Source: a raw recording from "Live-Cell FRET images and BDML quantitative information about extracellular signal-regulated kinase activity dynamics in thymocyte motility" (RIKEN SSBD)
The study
The authors use two-photon time-lapse imaging of a nuclear FRET biosensor to record ERK activity and movement of mouse T-lineage cells in a lymph node of a living mouse, an explanted thymic lobe and thymic slices.

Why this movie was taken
It is one of several recordings of resident thymocytes in the cortex of living vibratome slices of Lck-EKAREV-NLS thymus; no treatment is recorded. T-lineage cells carry the biosensor; other cells express tdKeima. Left panel: green = biosensor (CFP + FRET), magenta = red channel (tdKeima and autofluorescence), blue = probably collagen second harmonic, white = autofluorescent cells. Right panel, same field: FRET/CFP ratio from blue (1.21, lower ERK activity) through green and yellow to red (1.81, higher); brightness follows intensity. Colour in autofluorescent bodies and dim gaps does not report ERK, and ratio scales differ between movies. Channel identities are inferred. Excitation 840 nm; single middle plane of three, 3 µm apart. Each panel is 127 µm wide. 20 frames, about 15 s apart, over 4.8 min, starting 4.5 min into the acquisition. Offset subtracted, smoothed, fixed contrast; no drift or bleaching correction. Nobody selected this excerpt for an event.

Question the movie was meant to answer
How do ERK activity and movement of thymocytes in the cortex vary between cells and over time?

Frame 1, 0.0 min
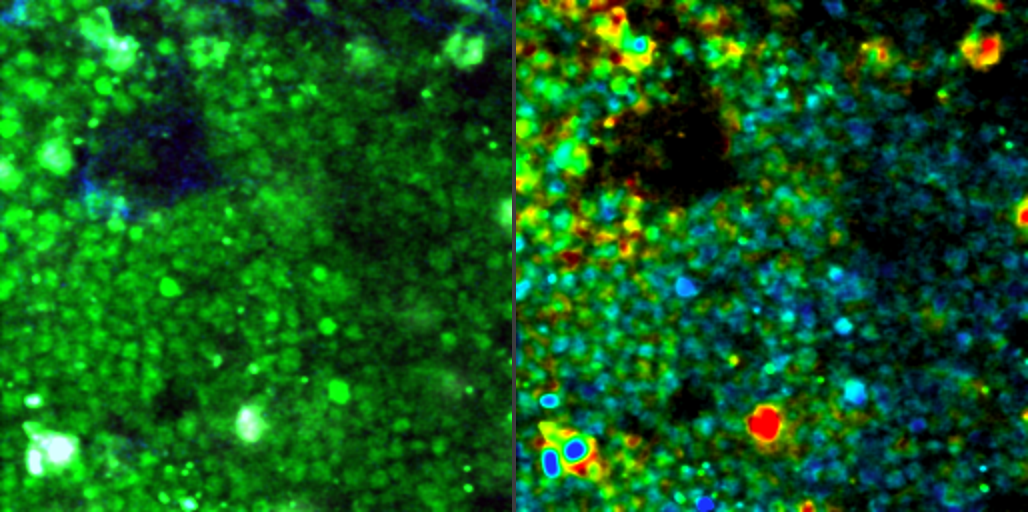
Double-positive thymocytes crowd the cortex, where in known biology they crawl among cortical epithelial cells and test their T-cell receptors against self-peptide–MHC. Receptor engagement activates ERK through Ras, Raf and MEK; its strength and duration help decide between positive selection and deletion, and in earlier work strong signals can slow or stop migration. EKAREV-NLS sits in the nucleus, so each small disc is a nucleus rather than a whole cell. When ERK phosphorylates the sensor, it folds and FRET/CFP rises. The recording will ask whether ERK activity and movement vary together.

At this moment ERK activity is uneven: most nuclei read low to intermediate, with higher readings mixed among them and more common around the collagen-edged, thymocyte-poor gap, probably a vessel or connective-tissue septum. The dimmer tissue away from it reads lower, but weak signal there makes the ratio less certain. A few compact, very bright nuclei also read low; they could be high expressors or condensing, dying cells. The large autofluorescent cells are probably macrophages, some perhaps loaded with engulfed thymocytes, and their extreme ratios say nothing about ERK. One frame cannot show whether any cell is moving or signalling transiently.

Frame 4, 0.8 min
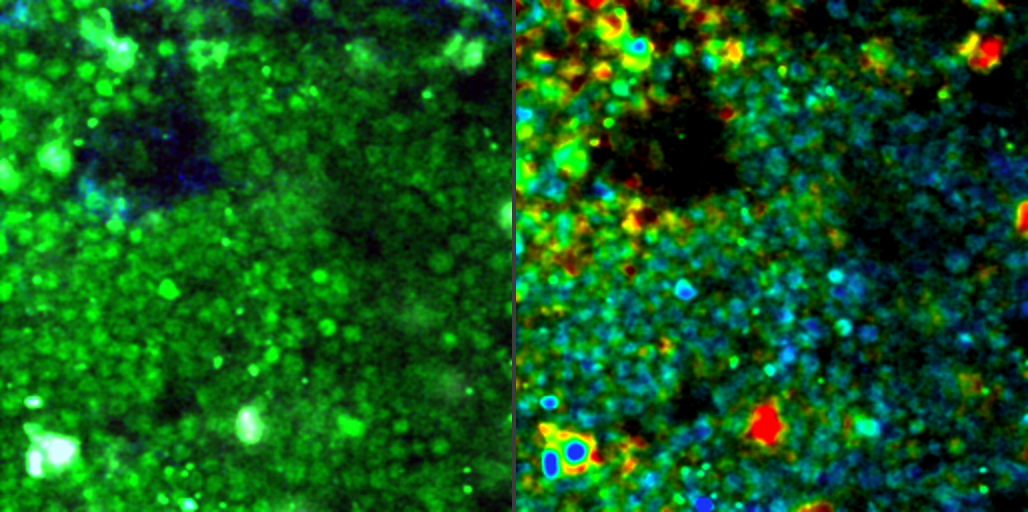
At least one cortical thymocyte is migrating, and it does so in a burst. The bright nucleus that lay to the right of the lone autofluorescent cell travels about 9 µm in 45 s, nearly all of it in the first 30 s and about 5 µm in the second step alone, then almost stops. Its FRET/CFP rises modestly from low toward intermediate as it takes that longest step. ERK may be rising as the cell moves, perhaps after brief receptor engagement, but the nucleus also becomes irregular, so a shift in focal plane and mixing with neighbours' signal could produce the same change. Its travel argues against my suggestion that it is dying.

Other bright, low-reading nuclei barely move, so low ERK activity does not by itself mean a cell is crawling. The large autofluorescent cells also hold position, which makes slice drift an unlikely cause of the travel.

Across the population, higher readings persist around the collagen-edged gap, while individual small patches flicker too much to count as ERK pulses.

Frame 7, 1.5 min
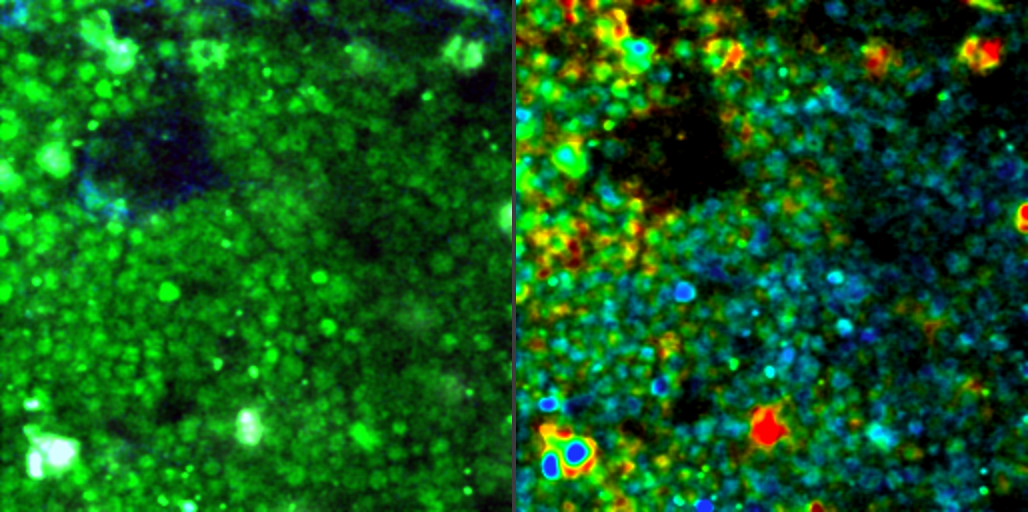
The travelling thymocyte beyond the lone autofluorescent cell resumes crawling after its pause. Its nucleus advances about 1 µm, then lengthens along its direction of travel and gains the rest of its roughly 4 µm over the last two steps. Such stop-and-go movement is expected in crowded cortex, where a cell may have to squeeze its nucleus between neighbours; the cause of the pause is not visible.

Its FRET/CFP does not keep rising and now reads slightly lower. This weakens my suggestion that ERK activity rises as the cell moves, although focus or mixing with neighbours could contribute to either change.

A second thymocyte is probably crawling too. A dim, low-reading nucleus beside the autofluorescent cluster shifts 3–4 µm toward the small bright body above that cluster, and at 1.5 min a much brighter crescent lies against that body. One cell rising into the imaged plane as it squeezes past would explain both, but the link between them is uncertain.

The brightest nucleus in mid-cortex wavers in shape and ratio but stays low and in place, so absence of travel does not come with sustained high ERK. Higher readings persist beside the collagen-edged gap, which fits a lasting regional difference, real or optical, rather than a spreading ERK wave.

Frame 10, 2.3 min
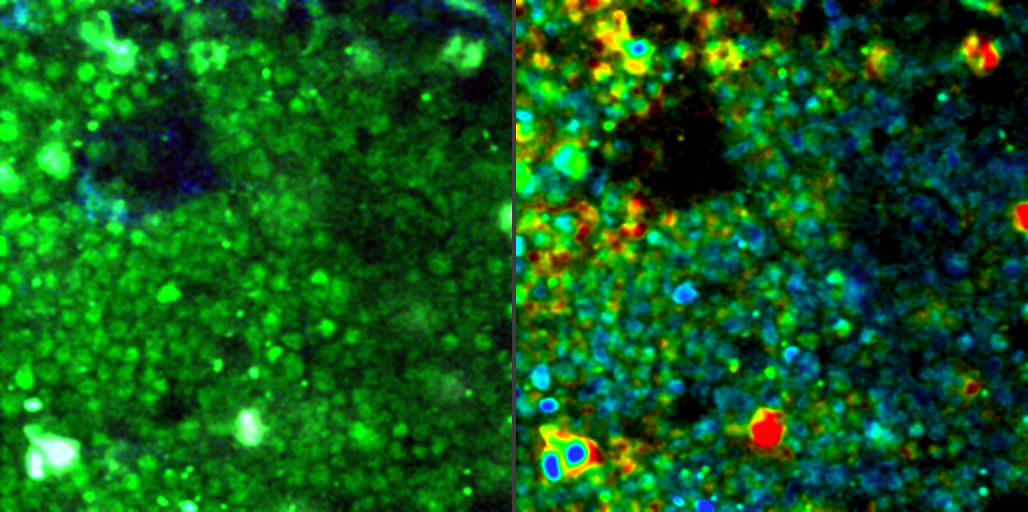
The second thymocyte squeezes past the small bright body above the autofluorescent cluster, then pauses. The crescent-shaped nucleus lying against that body at 1.5 min stretches away from it into a tapered shape about twice as long as wide, advances roughly 7 µm in 30 s, and then rounds up with only about 1 µm of further shift. It is also much brighter than the dim nucleus that approached earlier, so the cell has probably come up or down into the imaged plane as well as crawling across it. Its FRET/CFP stays low and wavers without a trend, so neither its advance nor its halt comes with a clear ERK rise.

The earlier traveller has stalled again, moving no more than about 1 µm, and its nucleus fades markedly. It is probably slipping out of focus, so vertical crawling could continue unseen. Its reading stays low to intermediate, so this stall does not look like a strong ERK-linked stop.

The brightest mid-cortex nucleus changes outline but stays in place with low ERK activity. Higher readings still cluster near the collagen-edged gap.

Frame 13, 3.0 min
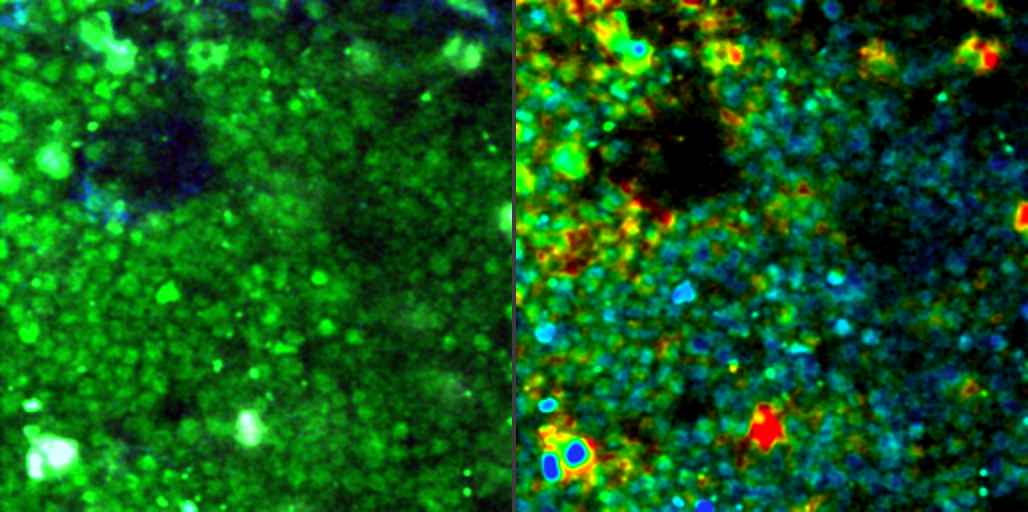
The second thymocyte was only pausing: it now crawls about 11 µm farther from the small bright body above the autofluorescent cluster, toward the collagen-edged gap, in 45 s. Its nucleus stretches into a thin rod along the path during the first step of nearly 6 µm, moves about another 5 µm as it rounds up, then almost stops. The cell probably threads its stiff nucleus through a narrow gap between packed neighbours, with actomyosin contraction likely supplying the force.

Its FRET/CFP stays low throughout. The slight rise while the nucleus is thin could be neighbours' signal mixing in, and it fades on rounding. This thymocyte therefore starts and brakes without a clear ERK pulse, so ERK-linked stopping does not explain this pause.

A third thymocyte begins to deform and move. Its bright, low-reading nucleus, between the brightest mid-cortex nucleus and the first traveller's starting point, had been nearly still since early in the recording; it now stretches and shifts 2–3 µm.

The earlier traveller reappears 3–4 µm farther along its route as a weaker nucleus and keeps fading, consistent with leaving the plane. The brightest mid-cortex nucleus remains in place at low ERK activity, so both mobile and stationary cells can read low. Higher readings persist near the collagen-edged gap, though individual patches still flicker; in one frame a bright, very low-reading nucleus briefly occupies a spot at the field's edge, so exchange of cells alone can mimic an ERK change.

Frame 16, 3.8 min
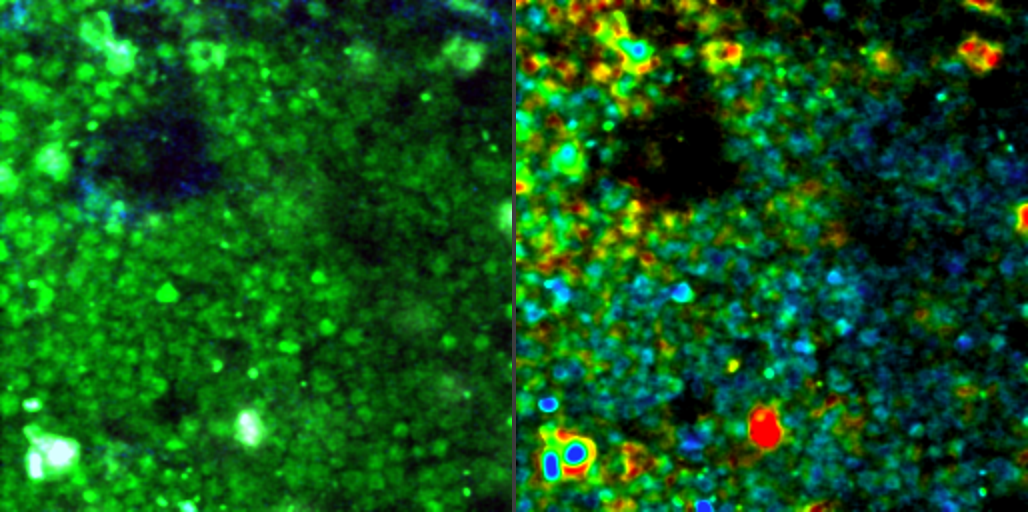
The second thymocyte resumes its advance toward the collagen-edged gap. After about 1 µm in the first step, its nucleus most likely makes the longest step yet, about 7 µm in 15 s, again drawn out into a narrow shape, and then slows to about 2 µm as it broadens. It ends some 10 µm beyond its last stop, beside a second small bright spot in the tissue. The nucleus changes so much during the long step that replacement by another cell cannot be excluded, but the unbroken path and similar reading favour one cell. Its FRET/CFP stays low before, during and after the step, so this restart also lacks a clear ERK rise.

The third thymocyte behaves differently. Its nucleus is a rod about 2 µm wide and 6 µm long, yet it shifts only 1–2 µm over the interval. A thin nucleus is therefore not always moving fast; the cell may be wedged in a tight gap, though what holds it is not visible. It too reads low.

The brightest mid-cortex nucleus changes outline but stays in place at low ERK activity. Beside the gap, patches along the lower border flicker while the region as a whole keeps its higher reading, which fits variation among cells, focus and noise within a lasting regional difference rather than a coordinated ERK change.

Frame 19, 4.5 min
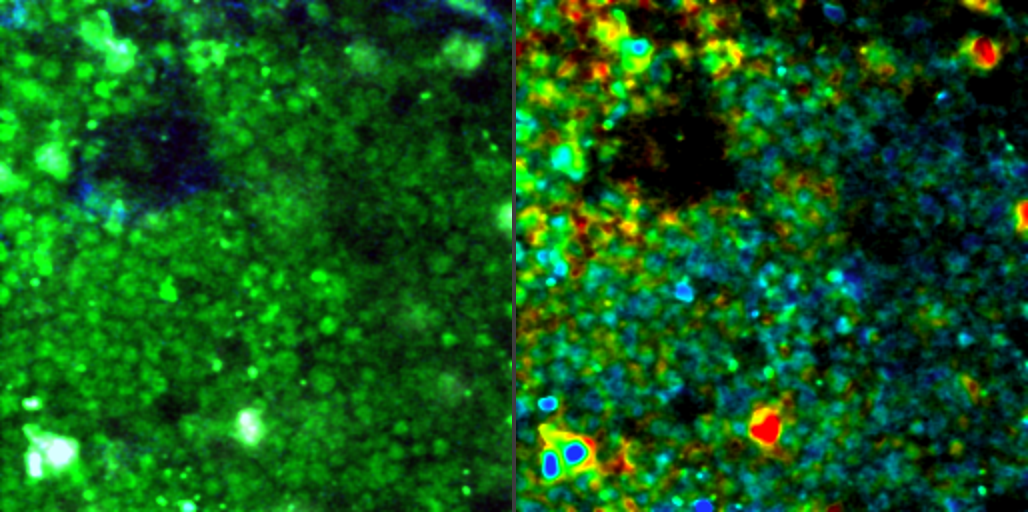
The second thymocyte keeps crawling into the high-reading region beside the collagen-edged gap without itself reading high. Its nucleus passes the second small bright spot and advances about 5 µm in 30 s, then several more as its outline merges with brighter neighbours, which makes the last step less certain. The core of the nucleus stays low; only its margins read higher, as expected if neighbours' signal mixes in. A low-ERK cell can therefore enter this region, so its higher average reflects a mixture of cells.

The third thymocyte breaks out of its stall: its nucleus rounds up, moves about 4 µm in 30 s, and fades, probably leaving the plane. Near the lone autofluorescent cell, a bright low-reading nucleus that was in view at 3.8 min is gone one frame later, too briefly seen to call it crawling across the plane.

The brightest mid-cortex nucleus pushes out a narrow tail, clearest in the last 15 to 30 s, but its body stays in place at low ERK activity, so deformation alone is not migration. Over these minutes, low ERK accompanies both movement and arrest, with no convincing ERK pulse linked to either.

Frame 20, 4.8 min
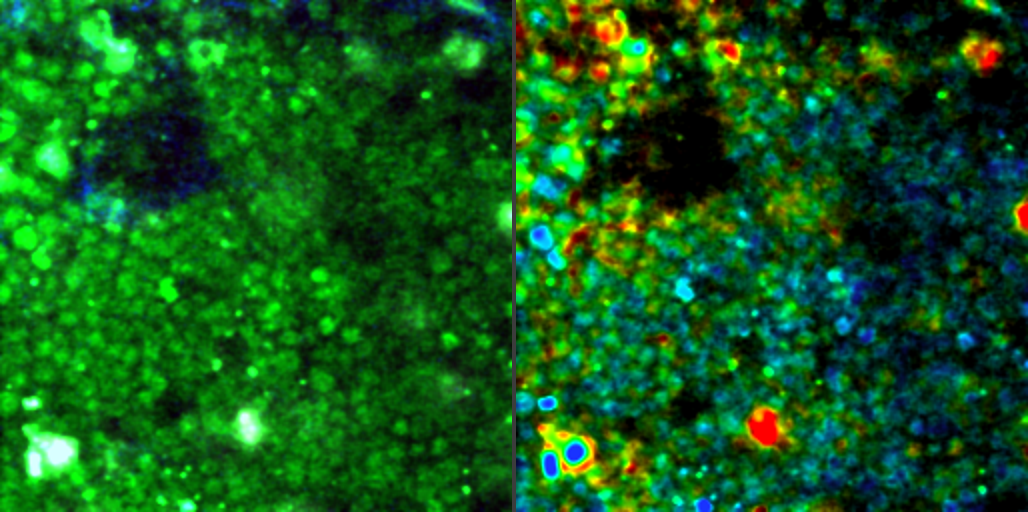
Another thymocyte nucleus moves into the imaged plane within the group between the collagen-edged gap and the autofluorescent cluster, while the second thymocyte pauses beside it. In 15 s a broad, bright nucleus about 6 µm across appears where the signal was weaker and read high; the reading there drops to low. This is one cell replacing others in the plane, not a fall of ERK activity within a cell, and it shows how cell exchange can produce sudden local ratio changes. Small bodies nearby and in the rest of the cortex hold position, so local crawling through depth is more likely than a shift of the slice.

The elongated nucleus against its lower edge lies within about 1 µm of where the second thymocyte was last seen and is probably that cell. Both nuclei read low beside higher-reading neighbours, which supports a mixed population near the gap rather than uniformly raised ERK activity.

The brightest mid-cortex nucleus draws in its tail and becomes notched; it reads slightly higher but stays low and in place, within its usual wavering. Over 4.8 min, ERK activity differs among cells and regions more clearly than it changes with movement; brief or weak coupling remains possible.

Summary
Cortical thymocytes crawl among epithelial cells and, as known from other work, test their receptors against self-peptide–MHC, with engagement activating ERK. The nuclear sensor here reports both nuclear position and ERK activity.

From 0.0 min, ERK activity was uneven: most nuclei read low to intermediate, with more high readings around the collagen-edged gap, a difference still present at 4.8 min. Most of the packed nuclei could not be followed individually.

A few bright, low-reading cells showed stop-and-go crawling. One beyond the lone autofluorescent cell travelled about 9 µm by 0.8 min, paused, advanced about 4 µm by 1.5 min, stalled, then crept on and faded by 3.0 min, probably leaving the plane. A second squeezed past the small bright body above the autofluorescent cluster by 1.8 min, paused, moved about 11 µm by 3.0 min and about 10 µm more by 3.8 min, and continued toward the gap, some 30 µm in under 3 min if it is one cell throughout. A third, nearly still at first, thinned into a rod from about 3.0 min, then moved off and faded after 3.8 min. At 4.8 min another low-reading nucleus entered the plane near the gap. The brightest mid-cortex nucleus changed shape but stayed in place.

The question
The movie answers partly. Variation between cells is clear: low- and high-reading nuclei lie side by side in every frame, and the region around the gap reads higher from 0.0 to 4.8 min, even when nuclei of similar brightness are compared, though depth and background may contribute. Movement also varies: the second traveller's net speed of about 11 µm/min falls between values reported for thymocytes before (6–8) and after (12–16) positive selection [PMC4528182], whereas the mid-cortex nucleus never travels; yet all the followed cells read mostly low. Variation over time is poorly resolved. The first traveller's modest rise by 0.8 min was not sustained, the field's typical reading stayed almost constant, and small-patch flicker does not carry over from one frame to the next, so it is mostly noise or neighbour exchange. No convincing ERK pulse accompanied starting or stopping. In other work, strong negative-selecting ligand stops cortical thymocytes within minutes [PMC3660248]; nothing followed here resembles such a sustained, high-ERK arrest. Followable cells were few, bright and low-reading, so coupling elsewhere remains possible.

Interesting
1. The few nuclei that stand out most from their neighbours, including the travellers, mostly read low, but brightness does not predict the ratio among the other nuclei. Standout cells could be a distinct thymocyte state or high expressors; dying cells are possible only for stationary ones. Confidence is moderate, because few cells contribute. A phosphorylation-dead sensor, MEK inhibition, and death and maturation markers would separate these.

2. Higher readings persist beside the collagen-edged gap, although low-reading thymocytes enter the region. A perivascular or septal niche might raise ERK through ligands or chemokines, but collagen-associated or autofluorescent signal could mimic this. Confidence is moderate for the pattern, low for an ERK cause. Vessel and stromal staining, phospho-ERK staining and MEK inhibition would test it.

3. The second traveller's nucleus became thin during its two longest steps (by 2.5 and 3.5 min), whereas the third's stayed a thin rod while almost still (3.0–3.5 min). Nuclear squeezing may both accompany fast advance and limit it in packed cortex. Confidence is moderate, from two cells and one plane. Faster volumetric imaging with a membrane label, plus myosin II inhibition or altered lamin levels, would test it.

